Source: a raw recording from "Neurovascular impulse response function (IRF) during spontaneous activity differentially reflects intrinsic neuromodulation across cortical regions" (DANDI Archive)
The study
The authors image the dorsal cortex of awake, head-fixed mice by wide-field microscopy and ask whether the coupling between neuronal activity and blood vessels depends on neuromodulation and arousal, and whether it differs across cortical regions.

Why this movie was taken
It is one of many recordings of spontaneous activity, without stimulus, and may be uneventful. Male Thy1-jRGECO1a mouse Thy1_307 (P146) with a GRAB-NE sensor. One hemisphere, front up, midline at left; the picture may be rotated or mirrored. Four simultaneous panels, brighter meaning more: neuronal calcium (jRGECO1a dF/F, -5.2 to +12.9%), norepinephrine (GRAB-NE dF/F, -9.3 to +4.1%), total hemoglobin change (blood volume, -3.7 to +8.7 uM), deoxyhemoglobin change (-4.7 to +2.8 uM). Vessel outlines or dimming in the first two can be artefacts. Single cells are not resolved. 188 frames over 37.4 s, 0.2 s apart, each averaging two; light smoothing; no motion or bleaching correction by the movie's makers. No scale. Pupil (fraction of eye diameter, run median 0.62): 0.64-0.68 until 6 s, mostly 0.60-0.63 until 22.5 s, lowest 0.57 at 24-25.5 s, peak 0.70 at 31.5-33 s. Whisking varies, lowest at 22.5-24 s.

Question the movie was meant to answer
How do calcium, norepinephrine and hemoglobin signals vary over time and across the cortex, and how do they relate to each other and to pupil size?

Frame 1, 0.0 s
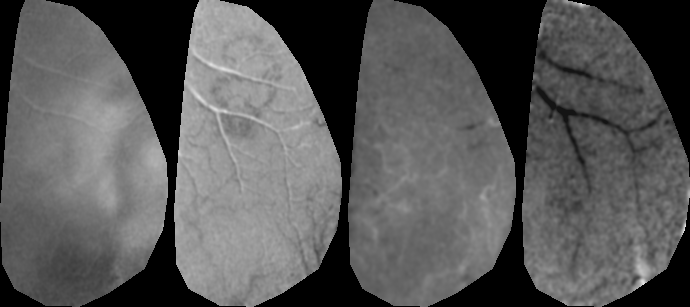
In this awake mouse's dorsal cortex, excitatory neurons, noradrenergic axons and blood vessels share the same tissue. Thy1-driven jRGECO1a reports pooled calcium, mainly from pyramidal cells and their processes, while GRAB-NE reports norepinephrine released by axons of the locus coeruleus. From other work, active neurons and astrocytes dilate arterioles within about a second, so blood volume rises and fresh blood dilutes deoxyhemoglobin in the downstream veins. Norepinephrine can instead constrict vessels, and it rises with arousal, as the pupil does. The recording asks how these signals track one another without a stimulus.

The cortex starts in a moderately aroused state, with the pupil at 0.64-0.68, slightly above its median. Neuronal activity is already regional: calcium is higher in frontolateral and lateral cortex, probably somatosensory, and lowest in a posterior patch, probably visual. GRAB-NE is much more even, as expected of a diffuse projection, but sits nearly 2% below its baseline. Part of that deficit fits absorption by the modestly raised blood volume, so it does not by itself show low norepinephrine. Faintly brighter branches in the blood map are probably arterioles. Deoxyhemoglobin is low throughout the tissue and lowest in large vessels running toward the midline, probably veins, so the whole hemisphere carries unusually oxygenated blood, perhaps left from earlier flow that exceeded oxygen use.

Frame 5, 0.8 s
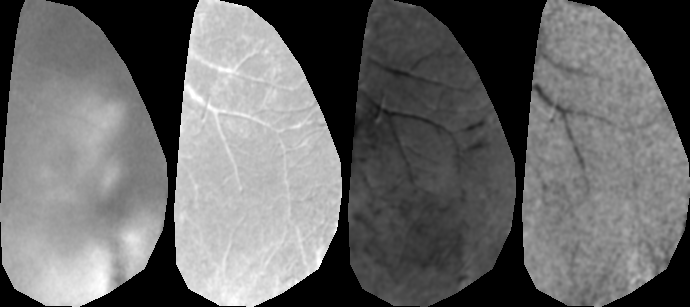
Activity in the dorsal cortex shifts in under a second. The calcium seen earlier in frontolateral and lateral cortex fades by 0.4 s. Pyramidal networks then fire again at frontolateral and posterolateral spots by 0.6 s, and by 0.8 s the posterior, probably visual, cortex has gone from quietest to most active. Its earlier silence was therefore a brief low phase, not a fixed regional difference. Such fast swings probably reflect synchronized recurrent and long-range excitation.

Blood is doing the opposite: volume falls almost everywhere, most in posterior and medial cortex, while deoxyhemoglobin rises back toward baseline in tissue and draining veins. Flow left from earlier is probably subsiding, and the posterior vessels have not yet had time to answer the new activity.

GRAB-NE brightens broadly by about 2.6%, mostly after 0.4 s, under a wide pupil. The falling blood volume, about 2 uM, can account for most of this, because less hemoglobin absorbs less fluorescence. Only the remainder could be norepinephrine released with the new activity, so a role for it in the constriction is unproven.

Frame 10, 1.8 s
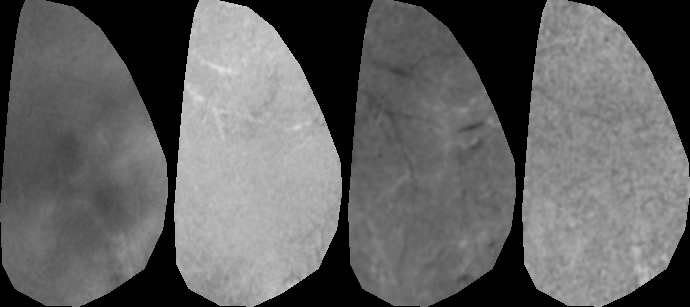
The pyramidal network ends its burst and the vessels begin their delayed answer. Calcium first strengthens along a central band, probably somatosensory, at 1.0 s while posterior cortex is still active. From 1.2 s it falls almost everywhere, nearing baseline by 1.8 s, with only the lateral and posterolateral edge lingering. Recurrent excitation probably collapses through inhibition and adaptation.

Blood volume stays low until about 1.2 s, then recovers as calcium falls. The posterior deficit disappears and fine bright branches, probably dilating arterioles, emerge by 1.8 s. A lag of nearly a second fits neurovascular coupling to the burst, though an independent vascular rhythm could contribute. Deoxyhemoglobin has returned near baseline by 1.2-1.4 s and only starts to dip again by 1.8 s, so washout is just beginning.

Tissue GRAB-NE stays bright until 1.4 s and then drops by more than 1% within 0.2 s as the blood refills. Absorption by the returning blood therefore explains much of its change, and no separate norepinephrine signal needs to be invoked. Its vessel lines, sharpest at 1.4 s and mostly gone by 1.8 s, probably reflect absorption or movement.

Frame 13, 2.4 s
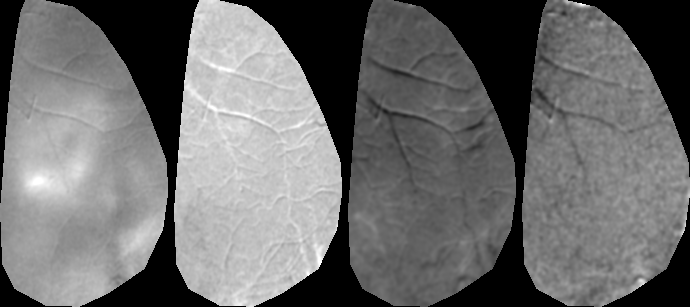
A new wave of pyramidal activity begins within a few hundred milliseconds of the last burst. Calcium rises along a faint central band and strongly at the posterolateral edge by 2.0 s, spreads through central and medial cortex by 2.2 s, and condenses by 2.4 s into an intense focus near the midline, probably in limb or trunk somatosensory cortex.

The animal probably moved: at 2.2 s vessels throughout GRAB-NE acquire paired bright and dark edges, a sign of brain displacement. Movement feedback could therefore be recruiting this focus, though spontaneous recurrent excitation remains possible. The same edges appear in the hemoglobin maps, so the dark vessels at 2.4 s are not reliable evidence of constriction or venous washout.

Away from vessels, GRAB-NE is just below baseline at 2.0 s and climbs by about 1% by 2.4 s. Blood volume slips back only slightly over the same time, too little to explain the whole rise, so some norepinephrine release with movement and firing is plausible. Blood volume shows no increase at the new calcium focus; any dilation there would still be too early to see.

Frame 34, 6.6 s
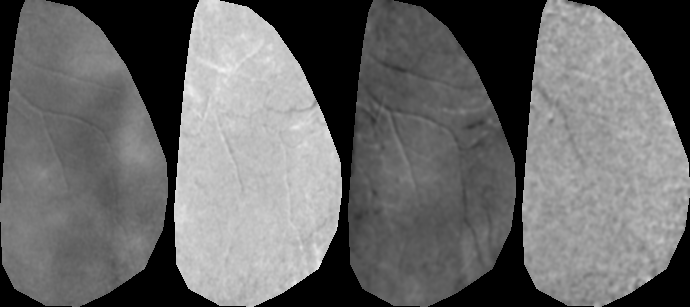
The somatosensory pyramidal network sustains repeated activity for nearly four seconds, then falls quiet. Calcium spreads from the midline focus into a broad central patch by 3.8 s, with a separate lateral spot, perhaps barrel cortex. At 4.2 s the centre reaches its strongest firing yet and posterior, probably visual, cortex joins abruptly, and both flare again at 4.8-5.0 s. By 6.0 s the central patch dominates, and by 6.6 s calcium is low except for a weak lateral rise. Recurrent excitation probably sustains the patch until inhibition and adaptation end it.

Arterioles answer in pulses: fine central branches fill at 3.2-3.8 s, fade, then a wide network fills at 5.2-5.6 s and has largely faded by 6.6 s. The second pulse trails the 4.2 s burst by about a second, as neurovascular coupling predicts, but movement may sharpen its branches. Venous deoxyhemoglobin is low at 3.8 and 5.6-6.0 s, with or after each filling, consistent with washout.

GRAB-NE peaks near +2% with the 4.2-4.8 s burst, dips as the arterioles fill, and recovers as they empty. The dip and its dark branches fit absorption. Over the whole span, however, GRAB-NE stays about 1% brighter than its blood volume predicts, under a wide pupil, so norepinephrine is probably truly raised here.

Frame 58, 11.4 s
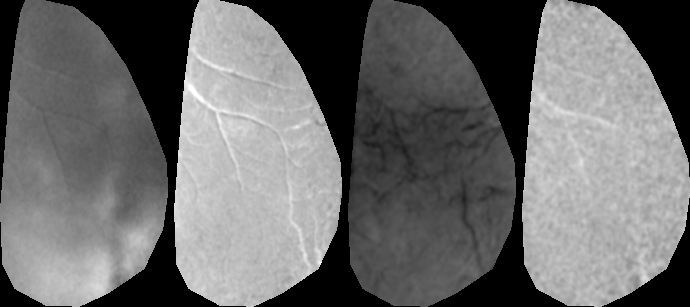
The somatosensory network goes quiet and its arterioles constrict twice, while activity moves to other areas. Central calcium reaches a deep low at 8.6 s, recovers briefly at 9.2-9.4 s, then sinks again by 10.0 s. A small posterolateral site, perhaps a higher visual area, fires at 7.4 s and again at 10.4-10.6 s; lateral cortex, probably barrel, fires at 8.8 s and frontolateral cortex at 9.0-9.2 s. By 11.4 s posterior, probably visual, cortex fires strongly and broadly, with a weaker medial-central rise.

Central branches empty into a clear dark network by 9.4 s, refill by about 10.0 s, and empty again by 11.4 s. Lost dilating drive from quiet neurons, delayed noradrenergic constriction, or a vascular rhythm could explain this. Deoxyhemoglobin rises and falls across the whole hemisphere, high at 8.0, 9.4 and 11.2 s and low at 8.6 and 10.2 s. So uniform a swing looks like a change in flow reaching all areas together rather than movement. Posterior vessels show no filling yet.

GRAB-NE swings opposite to blood volume, brightest at 9.2 s when the vessels are emptiest, as reduced absorption predicts. Allowing for that, it declines slowly over these seconds as the pupil narrows, so a real fall in norepinephrine is plausible.

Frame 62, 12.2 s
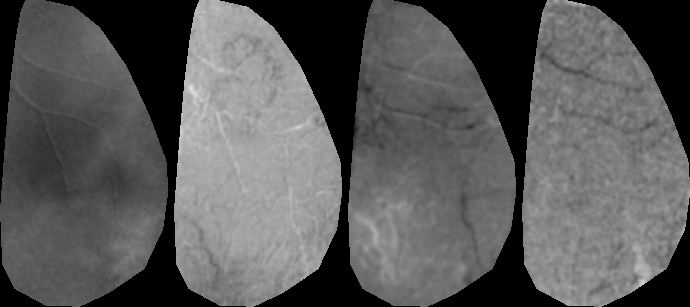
Posterior, probably visual, cortex now receives its vascular answer as its pyramidal burst ends. Calcium there fades from 11.4 s and is nearly gone by 12.2 s. Posteromedial branches, probably dilating arterioles, begin filling faintly at 11.8 s, stand out at 12.0 s and brighten further by 12.2 s, gaining blood beyond what the rest of the hemisphere gains. This local, delayed filling is the clearest sign yet of neurovascular coupling. It favours the medial side although calcium was also strong posterolaterally, perhaps because of arterial layout.

Central cortex also loses its dark, constricted network by 12.0 s, as its calcium sinks low again. The weak medial-central rise at 11.2-11.6 s could have helped reopen it, but blood volume rises by about 1-2 uM across the whole hemisphere at once, so conducted dilation, fading noradrenergic constriction or a global vascular rhythm probably contributes.

Deoxyhemoglobin falls broadly by 12.0 s, and frontal veins turn low by 12.2 s, consistent with rising flow. GRAB-NE dims by about 1.5%, most posteriorly where blood gathers, and its dark posteromedial line matches a filled arteriole, so absorption accounts for most of that loss.

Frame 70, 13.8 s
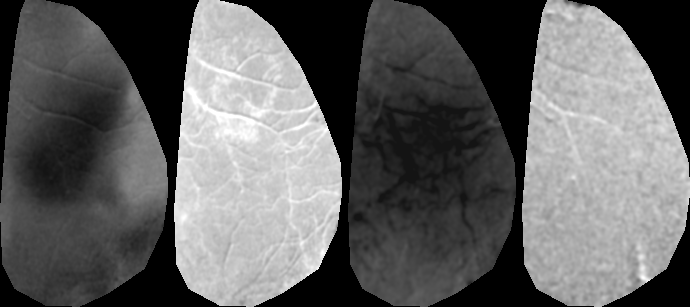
The somatosensory network enters another deep silence while its vessels constrict. Central calcium, already low, plunges by 13.6 s to about the depth seen at 8.6 s, and recovers only slightly by 13.8 s, when lateral, probably barrel, cortex is active. A small posterolateral site fires at 12.8-13.2 s. The plunge probably reflects synchronized loss of recurrent excitation; its partial recovery while blood volume still falls argues against a purely hemodynamic artefact.

Posteromedial filling peaks around 12.4-12.6 s and fades by 13.2 s, as expected of a transient response to the ended burst. Central branches lose blood from 12.8 s and form a dense, dark network by 13.8 s. Because this constriction precedes the calcium plunge, earlier quiet or a global signal must have started it. Deoxyhemoglobin rises broadly and veins switch from low to high by 13.8 s, consistent with slowing flow and continued oxygen use.

GRAB-NE brightens from 13.0 s, alongside constriction, by no more than the shrinking blood volume predicts, and its brightest patch overlies blood-poor cortex. With a steady pupil, nothing here shows added norepinephrine driving the constriction.

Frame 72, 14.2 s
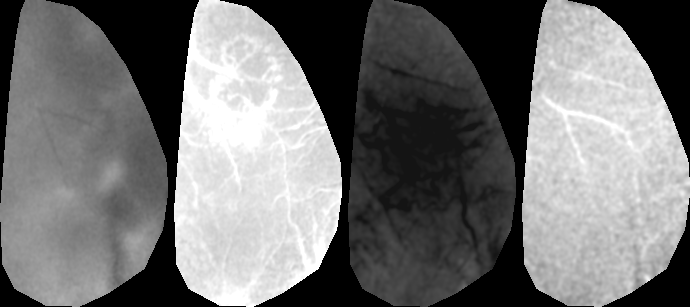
The cortex leaves its deep silence while its vessels reach their tightest constriction so far. Central calcium largely recovers by 14.0 s, alongside a rising band just behind it. By 14.2 s activity has spread through medial and posterior cortex, with small posterolateral foci, while lateral, probably barrel, cortex falls quiet. Pyramidal networks are probably re-entering a shared active phase as recurrent excitation returns.

Central vessels constrict further, merging into a blood-poor area, and posterior cortex, which had been blood-rich a second earlier, now loses blood too. Calcium's return is too recent for dilation. Veins become strongly deoxyhemoglobin-rich, consistent with slower flow and continued oxygen extraction.

GRAB-NE brightens across the hemisphere to almost 3% by 14.2 s, most in frontal-central cortex where blood is scarcest. Reduced hemoglobin absorption accounts for about two thirds of that level. The rest is less than 1%, little more than its usual flicker between frames, and the pupil shows no matching dilation, so a small burst of norepinephrine is possible but not established. The curled structures in frontal cortex probably share the loss of absorption.

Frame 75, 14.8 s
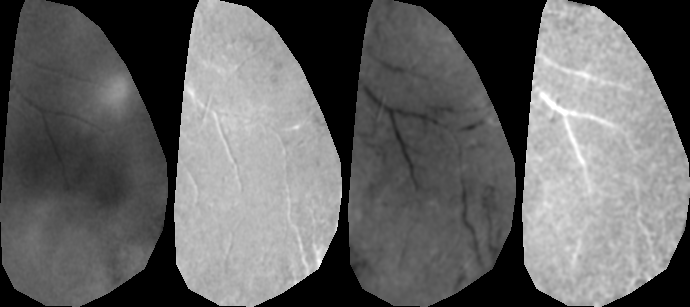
The central arterioles release their constriction and blood returns within about half a second. The blood-poor area shrinks to separate dark branches by 14.4 s, and most fine ones are gone by 14.8 s. The large veins remain blood-poor and rich in deoxyhemoglobin, as expected if arterioles refill first and washout lags. The brief calcium recovery around 14.0-14.2 s may have helped trigger dilation, but so broad and quick a reversal also fits a vascular rhythm.

Pyramidal activity does not hold: posterior foci persist at 14.4 s, then fade, and central, probably somatosensory, cortex sinks back into a low by 14.8 s. Meanwhile a discrete frontolateral focus, perhaps orofacial cortex, ignites at 14.6 s and strengthens, so the silence is regional. Refilling blood may exaggerate the central drop.

GRAB-NE collapses across the hemisphere by almost 3% in 0.6 s, its frontal-central peak and curled structures vanishing exactly as blood returns. With no change in the pupil, restored absorption explains most of this fall.

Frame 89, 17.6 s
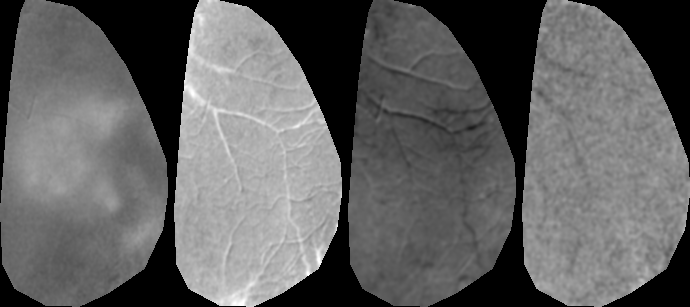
The somatosensory network alternates between silence and activity. Central calcium reaches another deep low at 15.2 s, recovers broadly by 15.8 s, contracts to medial and lateral sites at 16.2 s, falls again by 16.6 s, then ignites as a wide central patch with posterolateral foci at 17.4-17.6 s. This roughly 1.5-2 s rhythm probably reflects recurrent excitation repeatedly ended by adaptation and inhibition. Shifted vessel edges at 16.2 and 17.6 s suggest movement, so body feedback may drive the last burst.

Fine posterior branches, probably arterioles, fill by 15.2 s, about a second after posterior calcium rose at 14.0-14.4 s, and remain visible until 17.2 s, outlasting the firing. Central cortex is blood-poor at 15.8-16.2 s and refills to just above baseline by 17.0 s, plausibly answering the 15.8 s activity. Deoxyhemoglobin is high at 15.8-16.2 s and falls by 17.2 s, consistent with returning flow.

GRAB-NE brightens at 15.8-16.2 s as blood falls and dims as it returns; reduced absorption and movement explain that without norepinephrine release.

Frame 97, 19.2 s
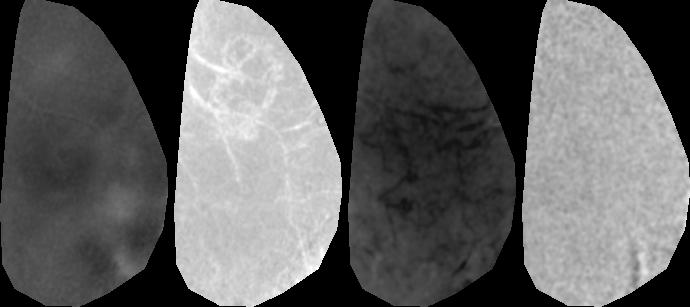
The central somatosensory burst ends, and activity appears next in lateral and then posterolateral cortex. Central calcium persists at 17.8 s but has faded by 18.2 s, when lateral, probably barrel, cortex is active. That shrinks to a small focus by 18.6 s, and posterolateral foci fire at 19.0-19.2 s while central cortex sits in a deep low. Adaptation and inhibition probably silence the centre while its neighbours fire in sequence.

The vessels do not give the expected answer. Draining veins and tissue are low in deoxyhemoglobin at 18.2-18.6 s, consistent with flow from earlier dilation, yet central blood volume does not clearly rise after the burst. It drops abruptly by 19.0 s into a dark branching network as deoxyhemoglobin climbs, suggesting constriction. Similar networks formed around 11.4, 13.8 and 16 s, so a recurring vascular or global drive may override local coupling.

GRAB-NE brightens as blood falls, and the curled frontal structures seen at 14.2 s return. Without pupil dilation, that repeat favours reduced absorption or movement over norepinephrine release.

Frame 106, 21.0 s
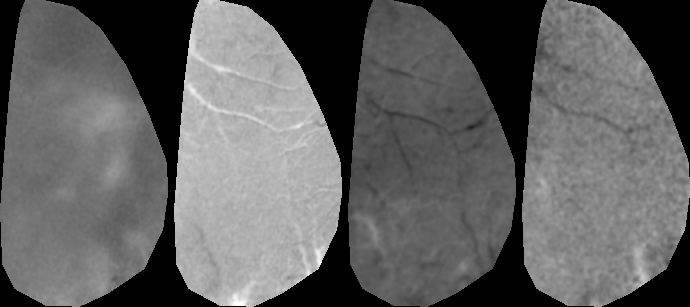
The central vessels empty as far as they did at 14.2 s and then refill, with oxygenation following. Blood volume is lowest at 19.6 s, then recovers, and most fine dark branches are gone by 20.4 s. Venous deoxyhemoglobin peaks later, at 19.8-20.0 s, and falls below baseline by 20.8-21.0 s. This order fits arterioles reopening first and washout following, although the large veins remain relatively blood-poor. Refilling begins within about 0.2 s of calcium's central return at 19.6 s, too soon for that activity to drive it; a vascular or body-wide rhythm is likelier.

Pyramidal activity moves to posterior, probably visual, cortex at 20.0 s, leaves a central low at 20.4 s with only the lateral edge active, and returns along a frontolateral band, perhaps forelimb or orofacial somatosensory cortex, by 21.0 s. A posteromedial arteriole fills faintly from 20.8 s, consistent with a local answer to the posterior burst.

GRAB-NE falls after 19.8 s with a steady pupil, as the returning blood predicts. Its curled frontal structures turn from bright to dark in step with frontal blood volume, so they are probably a fixed feature whose brightness hemoglobin modulates, even though the blood map shows no matching vessels.

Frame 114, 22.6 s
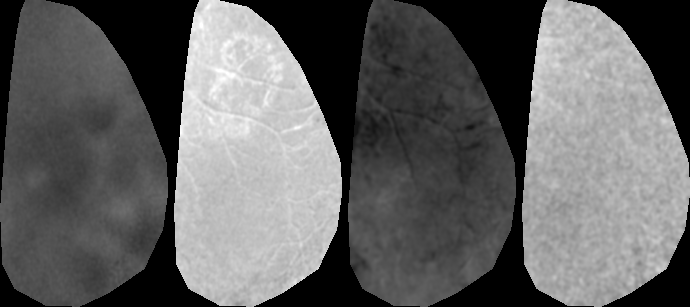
The somatosensory network builds one brief, patterned burst, then falls silent while its vessels constrict. Calcium along the frontolateral band, perhaps forelimb or orofacial cortex, is already raised at 21.2 s; by 21.4-21.6 s it peaks, and a medial patch, perhaps limb or trunk cortex, joins it. The recruitment over a few hundred milliseconds suggests long-range excitation or a shared thalamic input. Most of it decays by 22.0 s, leaving small medial and posterolateral foci within a quiet centre by 22.4 s.

Blood volume dips at 21.6 s and falls steadily from 22.4 s, darkest in frontal and medial-central cortex, and the posteromedial arteriole loses its filling. Yet a fine branch brightens at the medial patch by 22.4 s, followed by a faint pale area at 22.6 s, so this territory keeps more blood than the rest of the hemisphere. A local dilation about 0.8 s after the burst probably survives within a wider constricting rhythm. Deoxyhemoglobin climbs broadly, consistent with slowing flow.

GRAB-NE brightens as blood leaves, and the frontal curls return in another low-blood phase. Without pupil dilation, this again favours a hemodynamic effect over norepinephrine release.

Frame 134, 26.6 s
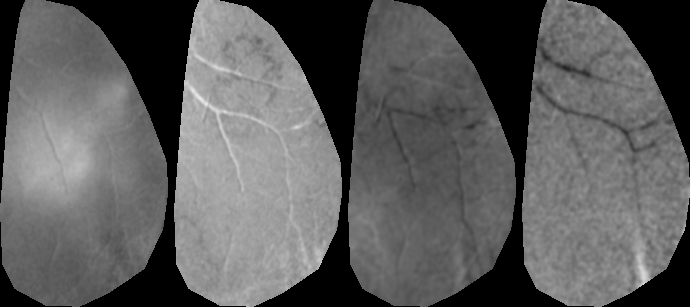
The cortex passes through its arousal low, then reoxygenates, and pyramidal firing returns to its centre. Blood volume bottoms around 23.2 s and rebounds by 24.0 s, although central cortex stays blood-poor beyond 25 s, while deoxyhemoglobin plateaus at its high from 23.4 to 24.6 s, consistent with sluggish flow and continued oxygen use. Washout then proceeds tributary by tributary: lateral and frontal veins clear by about 25.4 s, and the central branch stays deoxygenated until about 26.0 s.

That order matches the neurons. Calcium rises laterally from 23.2 s and frontally by 24.6 s; frontal branches, probably arterioles, fill at 25.2 s, while the slow-clearing central branch drains quiet cortex. Local coupling may thus shape a rebound that a broader rhythm started. After near-silence at 25.2-25.4 s, medial-central firing starts at 26.2 s and is strong by 26.6 s, too late to drive this washout.

GRAB-NE declines to about -1.5% with the narrowest pupil. Median blood volume only returns to baseline, which would not dim it that far, so this is the clearest sign so far of a real fall in norepinephrine.

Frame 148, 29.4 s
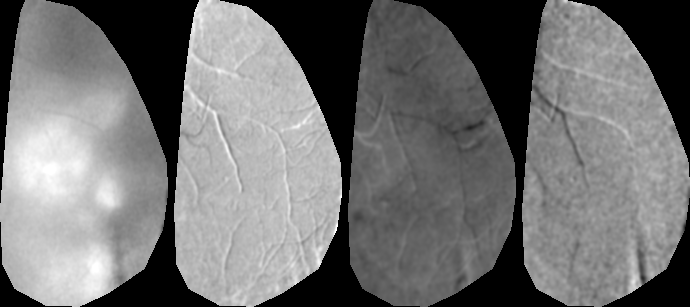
Cortical arterioles now answer pyramidal activity area by area, the strongest neurovascular coupling so far. Calcium peaks in the medial-central focus near 26.8 s, and central branches, probably arterioles, fill by 27.6 s and form a bright network by 28.0 s. Posterior, probably visual, cortex fires at 27.4-28.0 s, and its branches fill by 28.4 s. The blood thus repeats the neurons' order with a lag of roughly 0.5-1 s. Oxygen follows: the vein branch draining central cortex, the slow one before 26.6 s, becomes deeply deoxyhemoglobin-poor by 28.0-28.4 s and is still low at 29.4 s, while frontal veins are not.

Filling mostly fades by 29.4 s, after widespread neuronal silence at 28.4 s. The silence is short: a central patch and a lateral spot restart at 28.6-28.8 s, and by 29.4 s central, lateral and posterior networks fire together, too recently for dilation.

GRAB-NE darkens along filled arterioles, fitting absorption. Its rebound by 29.0-29.4 s could reflect recovering arousal, but falling blood volume and movement, suggested by double-edged vessels, also explain it.

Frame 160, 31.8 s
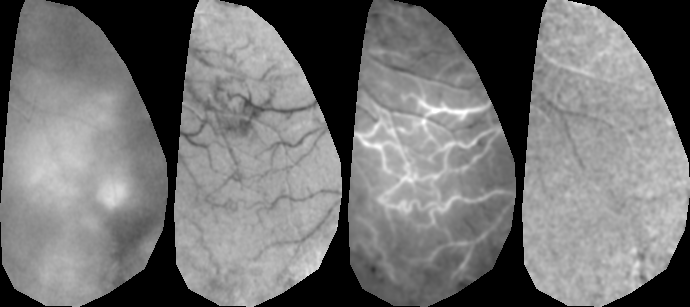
The cortical arterioles mount their largest dilation so far, answering sustained pyramidal firing. Central, probably somatosensory, and posterior calcium are both near their peak at 29.6-30.2 s, and frontal cortex is recruited most at 30.4-30.6 s. Firing declines slowly and is still well above baseline at 31.8 s, with a distinct lateral, perhaps barrel, focus. Medial-central branches fill from 30.2 s, roughly a second after this firing began. By 31.0 s the filling extends to frontolateral branches, eases briefly at 31.4-31.6 s, and is strongest at 31.8 s. Such spread beyond the active centre probably combines local coupling, dilation conducted along vessel walls and an arousal-related drive. Branches from the midline and lateral edge meet in a winding network, probably joining anterior and middle cerebral artery territories. Large veins do not fill comparably, and deoxyhemoglobin, low at 31.2 s, climbs back to baseline by 31.8 s, so oxygen use and the added blood have not yet been outrun by fresh inflow.

The pupil reaches its peak from 31.5 s. Tissue GRAB-NE dims only modestly despite much more absorbing blood, staying about 0.5% above what blood volume predicts, so elevated norepinephrine is plausible, without preventing dilation. Its dark branches match filled arterioles.

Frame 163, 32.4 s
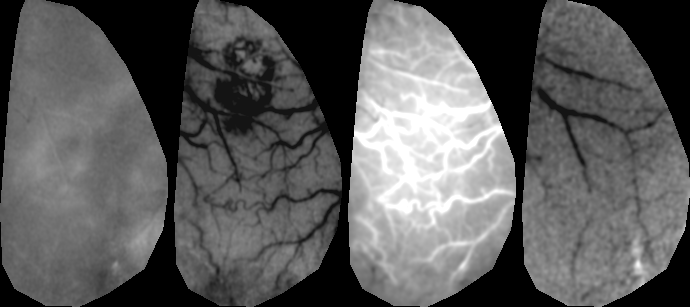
The arteriolar dilation grows into a hemisphere-wide blood flow surge and now reaches the veins. The winding arteriolar network fills further, and tissue between its branches gains blood, even into frontal and posterior cortex. Large veins that were relatively blood-poor at 31.8 s are blood-rich by 32.4 s. From 32.0 s their deoxyhemoglobin falls, deeply by 32.4 s, so fresh blood is arriving faster than tissue consumes oxygen. Arterioles first, then venous washout and filling, fits a real flow increase, although displaced vessel edges at 32.0 s suggest movement too.

Pyramidal activity is meanwhile ending: the lateral focus is nearly gone by 32.0 s, central calcium roughly halves and then falls close to baseline, and only the posterolateral edge rises by 32.4 s. The dilation is therefore a delayed response, probably widened by arousal or movement.

GRAB-NE dims strongly despite the peak pupil, so absorption by the added blood masks any change in norepinephrine. The frontal rings, without matching ring-shaped vessels, probably also reflect a local optical feature.

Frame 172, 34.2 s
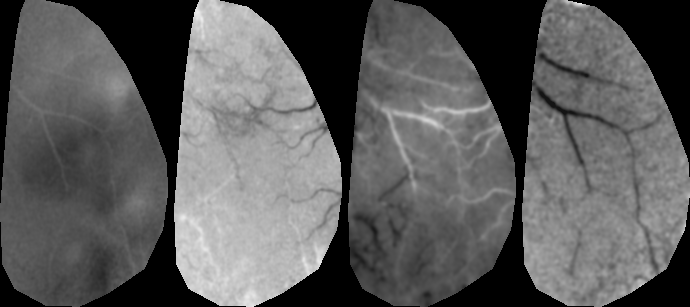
The flow surge ends: arterioles constrict first and the veins follow. Blood volume peaks at 32.6 s, then falls steadily. The fine medial-central branches and the winding network have mostly emptied by 33.6-34.0 s, while the large central vein, still draining the surge, remains blood-rich at 34.2 s. Deoxyhemoglobin is lowest around 32.8-33.2 s, when the washout reaches posterior veins, then recovers in tissue as flow slows; the veins stay more oxygenated than the tissue around them.

Lost pyramidal drive probably permits this constriction. Central calcium has reached baseline by 32.8 s, rises only weakly at 33.2 s, and drops below baseline by 34.2 s, and posterior cortex is quiet too, where medial branches become blood-poor by 34.0 s. Delayed noradrenergic constriction could add to it. New lateral and frontolateral foci at 34.0-34.2 s are too recent to dilate vessels; the bright vein lines in the calcium map probably reflect hemoglobin optics.

GRAB-NE brightens as blood leaves, most along emptied posterior branches, and the frontal rings fade in step. With the pupil still wide at 0.69, this is unmasking from absorption rather than evidence of new norepinephrine release.

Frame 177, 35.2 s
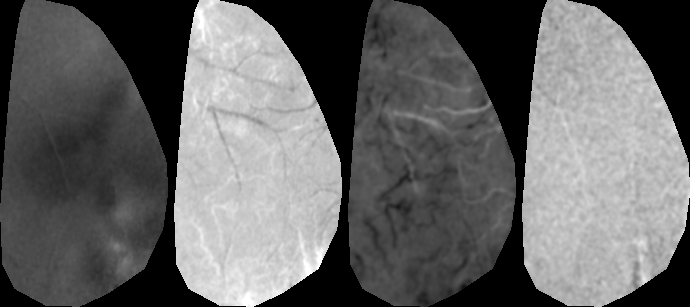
The flow surge's oxygen surplus runs out as constriction spreads from posterior into central cortex. Fine branches, probably arterioles, become blood-poor across medial-central cortex by 35.0-35.2 s, and the lateral branches lose their filling. Deoxyhemoglobin climbs steadily, and the deeply washed-out veins are back at baseline by 35.0 s and slightly above it by 35.2 s, while the large central vein still holds more blood than the tissue around it. Slower inflow with continued oxygen extraction explains this, with veins emptying last.

Pyramidal activity moves along the lateral cortex: a probably barrel focus peaks near 34.6 s and fades, then small posterolateral foci strengthen as the central low deepens. No lateral dilation follows within about 0.6 s of that peak, so the response is late, weak or overridden by the broader constriction.

GRAB-NE brightens as blood leaves. Its dark arteriolar tangle gives way to lines along the still-filled veins, so absorption remains a sufficient explanation; added norepinephrine cannot be excluded.

